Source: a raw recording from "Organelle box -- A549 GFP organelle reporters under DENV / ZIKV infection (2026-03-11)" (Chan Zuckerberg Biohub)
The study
Live A549 human lung adenocarcinoma cells, each well carrying one GFP-tagged organelle marker, were imaged in 3D every 6 h on a spinning-disk confocal in two uninfected wells, one Dengue-virus well and one Zika-virus well per marker.

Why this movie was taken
It is one uninfected control field (well A4) of the RPL36 set, for comparison with infected fields (C4 Dengue, D4 Zika) and a second control well (B4). Nobody chose it for what it shows, so it may be uneventful. Left: GFP-tagged RPL36, a marker for ribosomes, as a maximum projection that may not span the cells' whole depth; gamma 0.7, fixed contrast, the brightest parts can saturate. Right: label-free phase of the same field, one plane. 0.353 µm per pixel. Only 4 frames, at 0, 6, 12 and 18 h after the first frame; no virus was added to this well, and in the infected wells filming began a few hours after virus addition. No channel reports infection. Cells can move, divide or detach unseen between frames. Bleaching, drift and focus are uncorrected. Fields of one well may overlap and are not independent replicates.

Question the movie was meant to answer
Without virus, how do the distribution and brightness of GFP-RPL36, and the cells' shape, number and position, compare across 18 h?

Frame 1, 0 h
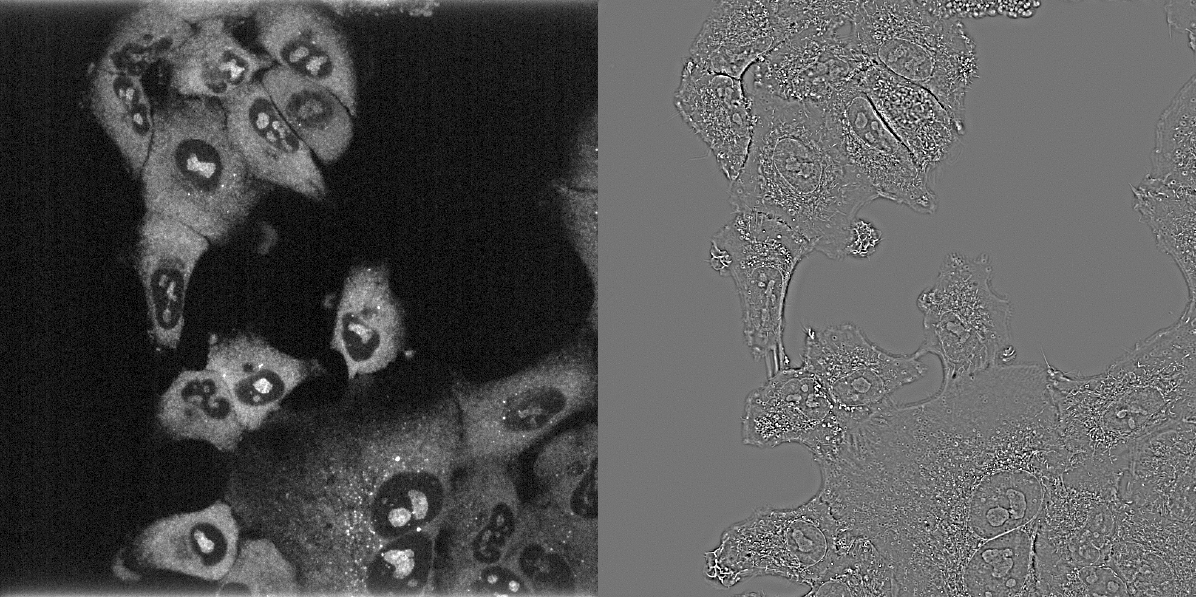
These A549 lung carcinoma cells carry a GFP tag on RPL36, a protein of the large (60S) ribosomal subunit, so the signal shows both where ribosomes are built and where they work. From other work, ribosomal proteins are made in the cytoplasm, imported into the nucleus and assembled with rRNA in nucleoli, and the pre-60S particles are then exported to join translation. The distribution here fits that pathway: RPL36 is concentrated in one to several compact or lobed nucleoli in nearly every nucleus, fills the cytoplasm fairly evenly, and is scarce in the nucleoplasm. Particles probably pass through the nucleoplasm quickly, and in HeLa cells another 60S protein, RPL27, is also degraded there if left unassembled (PMC1885954). GFP cannot separate assembled ribosomes from free RPL36, nor measure translation.

The cells form subconfluent islands with bare substrate available for spreading. A very broad, flat cell has dim cytoplasm, probably because it is thin, yet intensely labelled nucleoli; the two large nuclei lying close together there could mean it is binucleate. Its scattered bright puncta are unidentified, perhaps lysosomes or RPL36 aggregates. One compact cell of the upper island has unusually faint nucleoli and a poorly cleared nucleus, either because the cell is thick and its nucleus lies partly outside the imaged depth, or because it is nearing mitosis. No other cell suggests mitosis; a few small granular bodies at cell edges are probably debris or blebs.

With no virus added, the series tests how stable this nucleolar-cytoplasmic balance is while cells grow, move and perhaps divide over 18 h.

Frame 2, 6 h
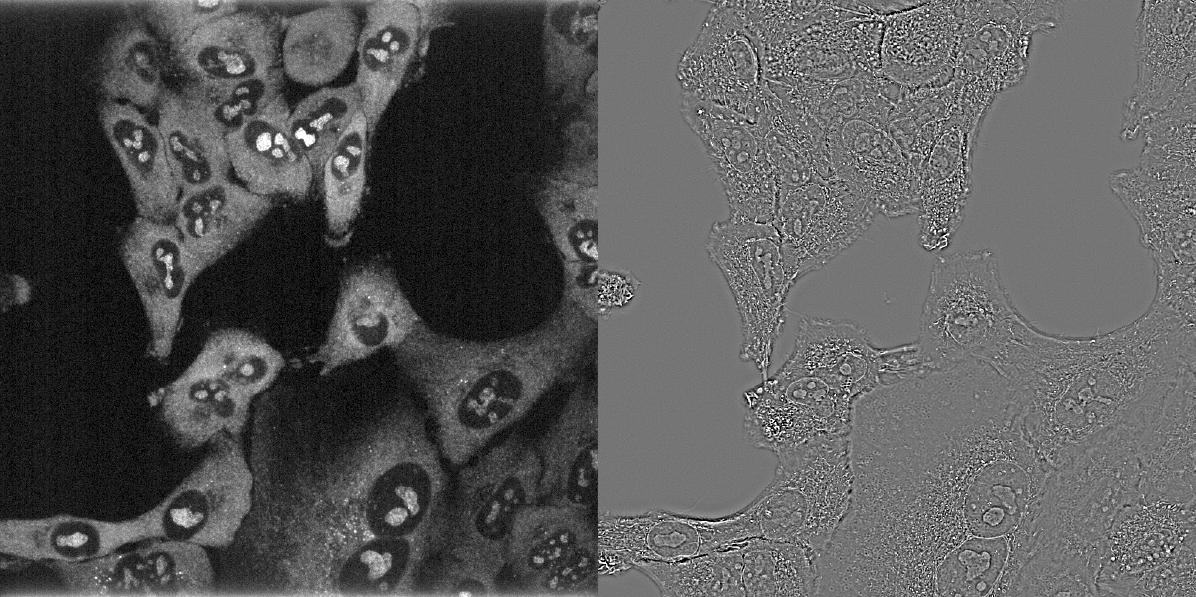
The uninfected culture keeps its ribosome-production pattern while more cells come to occupy the field. RPL36 still fills nucleoli and cytoplasm and stays scarce in the nucleoplasm, though a stable distribution cannot say how fast subunits are assembled or exported. One compact cell at the top of the upper island is the exception: it shows no nucleoli, and RPL36 is only about a quarter lower over its centre than around it. Mitosis could do this, since rRNA synthesis stops, nucleoli disassemble and the nuclear envelope opens (PMC3347620). However, no chromosome plate is visible, the cell is large (roughly 25 by 30 µm) and phase shows a thick granular body, so an interphase nucleus outside the imaged depth fits equally well. In another field of this well, a compact cell lacks clear nucleoli in two frames 6 h apart, too long for an ordinary mitosis.

Visible nuclei rise from about 19 to 27. Part of this is immigration: the sheet at the right edge, which showed only cytoplasm before, has carried nuclei into view. Division may add to it: where one large cell lay in the upper island, two smaller nuclei with several nucleoli now sit close together, and at the lower left two similar cells, each with one large nucleolus, lie end to end where one was seen. Cells have become tapered along the open edge, and the formerly isolated cell now touches a spreading neighbour. The broad cell keeps both nuclei. Some nucleoli are brighter and others dimmer, and RPL36 has not moved out of them, so nothing suggests a shared nucleolar stress.

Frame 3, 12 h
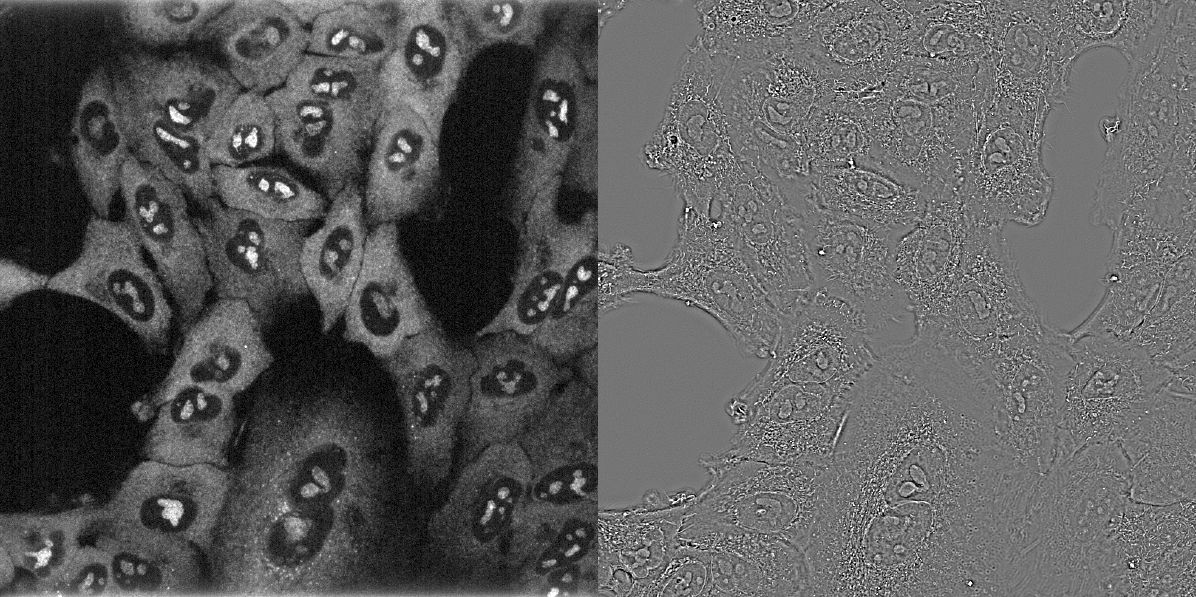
The uninfected cells are closing up their monolayer by crawling and spreading while ribosome production carries on. Cells now cover about 87% of the substrate, up from about 72%. The upper island and the sheet at the right edge have converged, so the gap between them has narrowed from roughly 50 to 20 µm, and the island now joins the cells below along a broader front. The tapered cell at its open edge appears to have moved roughly 35 µm to lie beside the formerly isolated cell, if the nuclei are matched correctly. This probably reflects lamellipodial spreading into free substrate, with new contacts slowing cells where they meet.

Visible nuclei rise again, from about 27 to 35, by further entry from the edges and probably some division. The compact, nearly uniform cell can no longer be recognised and every clearly visible nucleus has nucleoli. That fits either a completed mitosis with nucleolar reassembly or a thick cell flattening so that its nucleus enters the imaged depth; neither it nor any daughters can be identified.

The broad cell's two nuclei have moved about 30 µm together within one dim cytoplasm, strengthening the binucleate reading, and puncta remain around them. Its nucleoli look dimmer, whereas several small upper cells have bright ones. Across the field the cytoplasm is modestly dimmer and nucleoli are on average unchanged, which spreading, bleaching or focus could explain. RPL36 otherwise keeps its nucleolar-cytoplasmic pattern, so crowding has not visibly disturbed it.

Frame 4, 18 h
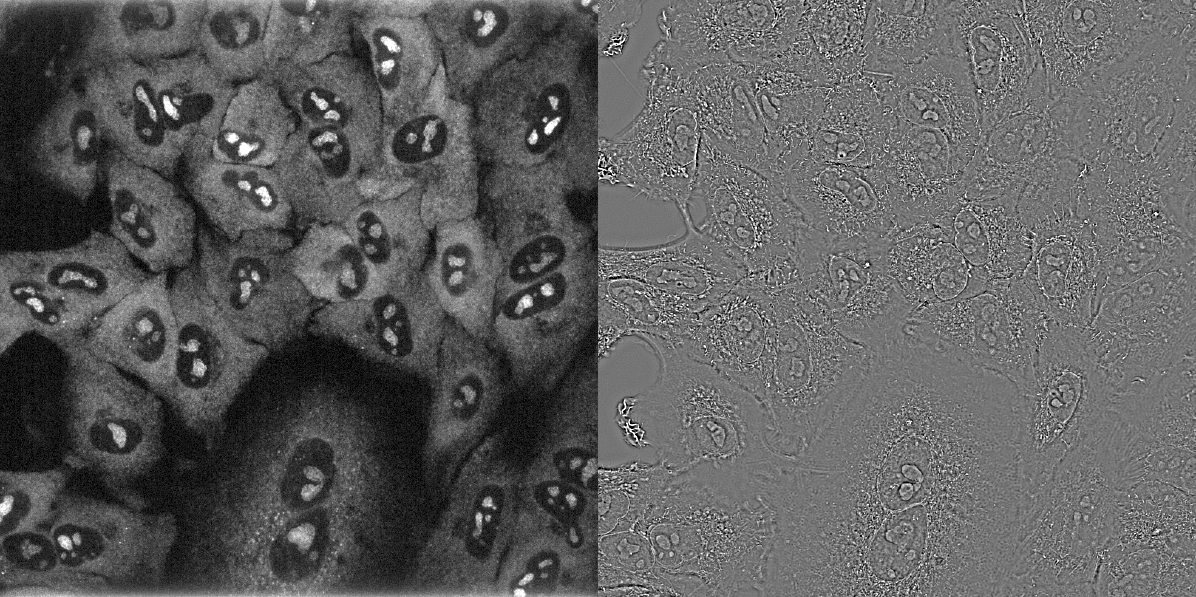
The uninfected cells have nearly closed their monolayer by spreading and regrouping, with no visible change in where ribosomal protein sits. Cells now cover about 95% of the substrate: the channel of bare substrate on the right is covered by touching cells, and the openings at the left edge have shrunk. The sheet does not simply advance: the two-nucleus pair bordering the lower-left opening has moved nearly 20 µm up against the upper island, with a boundary between the nuclei that was not evident 6 h ago. That boundary is not a new division, because two adjoining cells with a clear border can be followed from the first frame to this pair. They are therefore two long-standing neighbours whose border was hard to see while they lay closely apposed. The neighbour with one large nucleolus appears to have followed, by roughly 33 µm, loosening from the lower group. Its cytoplasm is dimmer and wider-edged, as expected if it flattened, though focus or bleaching could contribute.

Visible nuclei rise only slightly, from about 35 to 38, and are more crowded centrally; no cell is clearly in mitosis. Other close nuclear pairs seen 6 h ago remain side by side. The broad cell keeps its paired nuclei, dim cytoplasm and puncta, so these are long-lived features that arise without virus. Across 18 h, RPL36 stays nucleolar and cytoplasmic, while nucleolar brightness and shape vary widely between cells, which is the baseline any infection effect must exceed.

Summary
In these uninfected A549 cells, RPL36 marks both ends of the ribosome pathway: nucleoli, where 60S subunits are assembled, and cytoplasm, where ribosomes work. The nucleoplasm stays dark, probably because particles cross it quickly and, as shown for RPL27 in HeLa cells, unassembled protein is degraded there (PMC1885954).
- 0 h: Subconfluent islands with intact nuclei border bare substrate. A very broad, thin cell holds two large nuclei.
- 6 h: More nuclei are visible, partly because a sheet enters from the right edge. One compact cell has nearly uniform RPL36 and no nucleoli: mitosis, or a thick cell whose nucleus lies outside the imaged depth. Tapered cells extend into the gap.
- 12 h: The islands have joined. The uniform cell is no longer identifiable, and every clearly visible nucleus has nucleoli.
- 18 h: Touching cells cover the right-hand channel, while gaps remain at the left edge. Cells have regrouped individually rather than advancing as one sheet.

The broad cell keeps its paired nuclei and puncta throughout. The culture therefore spreads and crowds while keeping its nucleolar-cytoplasmic pattern.

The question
Partly answered. All four frames show RPL36 in nucleoli and cytoplasm and scarce in nucleoplasm, except in the uniform cell at 6 h and, weakly, a faint-nucleoli cell at 0 h. Visible nuclei number about 19, 27, 35 and 38. Immigration is visible at the right edge; no division is proven. Covered substrate rises from about 60% to 72%, 87% and 95%, and several cells move 20–35 µm.

Brightness is less clear. Typical cytoplasm is about 15–20% dimmer at 18 h than at 0 h when sampled around nuclei, while nucleoli change little on average. Cytoplasm also dims in three other uninfected fields, so this is not special to this field. Spreading, bleaching, focus, incomplete depth and newly arrived cells could contribute, and saturation may hide nucleolar change. One field cannot represent the well.

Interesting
1. Nucleolar RPL36 may rise relative to cytoplasm as the sheet fills. The typical ratio climbs from about 1.6 at 0 h to 2.3–2.5 at 12–18 h by one measure, but a second measure shows no rise here, and nucleoli dim in the broad cell, which can be followed throughout. Cells could be thinning, or assembly and export could be changing. Low confidence. Test with full-depth integrated intensity per cell, a volume dye, and rRNA pulse labelling at different densities.

2. Close nuclear pairs are common at 12 and 18 h, besides the persistent pair in the broad cell. They could be recent daughters, neighbours or failed cytokinesis. The lower-left pair are neighbours already separated by a border at 0 h, so closeness alone does not mean a recent division. Binucleation is fairly likely for the broad cell, whose nuclei move about 30 µm together between 6 and 12 h. Test with a membrane label, DNA content and imaging every 10 minutes.

3. The broad cell has bright perinuclear puncta and a very dim periphery, although phase shows it extending there. The edge may be thin or ribosome-poor, and the puncta may be lysosomes or RPL36 aggregates. The pattern is present at all times, with the most bright puncta at 0 h, but its cause is unknown. Test with LysoTracker, untagged controls for autofluorescence, rRNA FISH and a cytosolic volume marker.

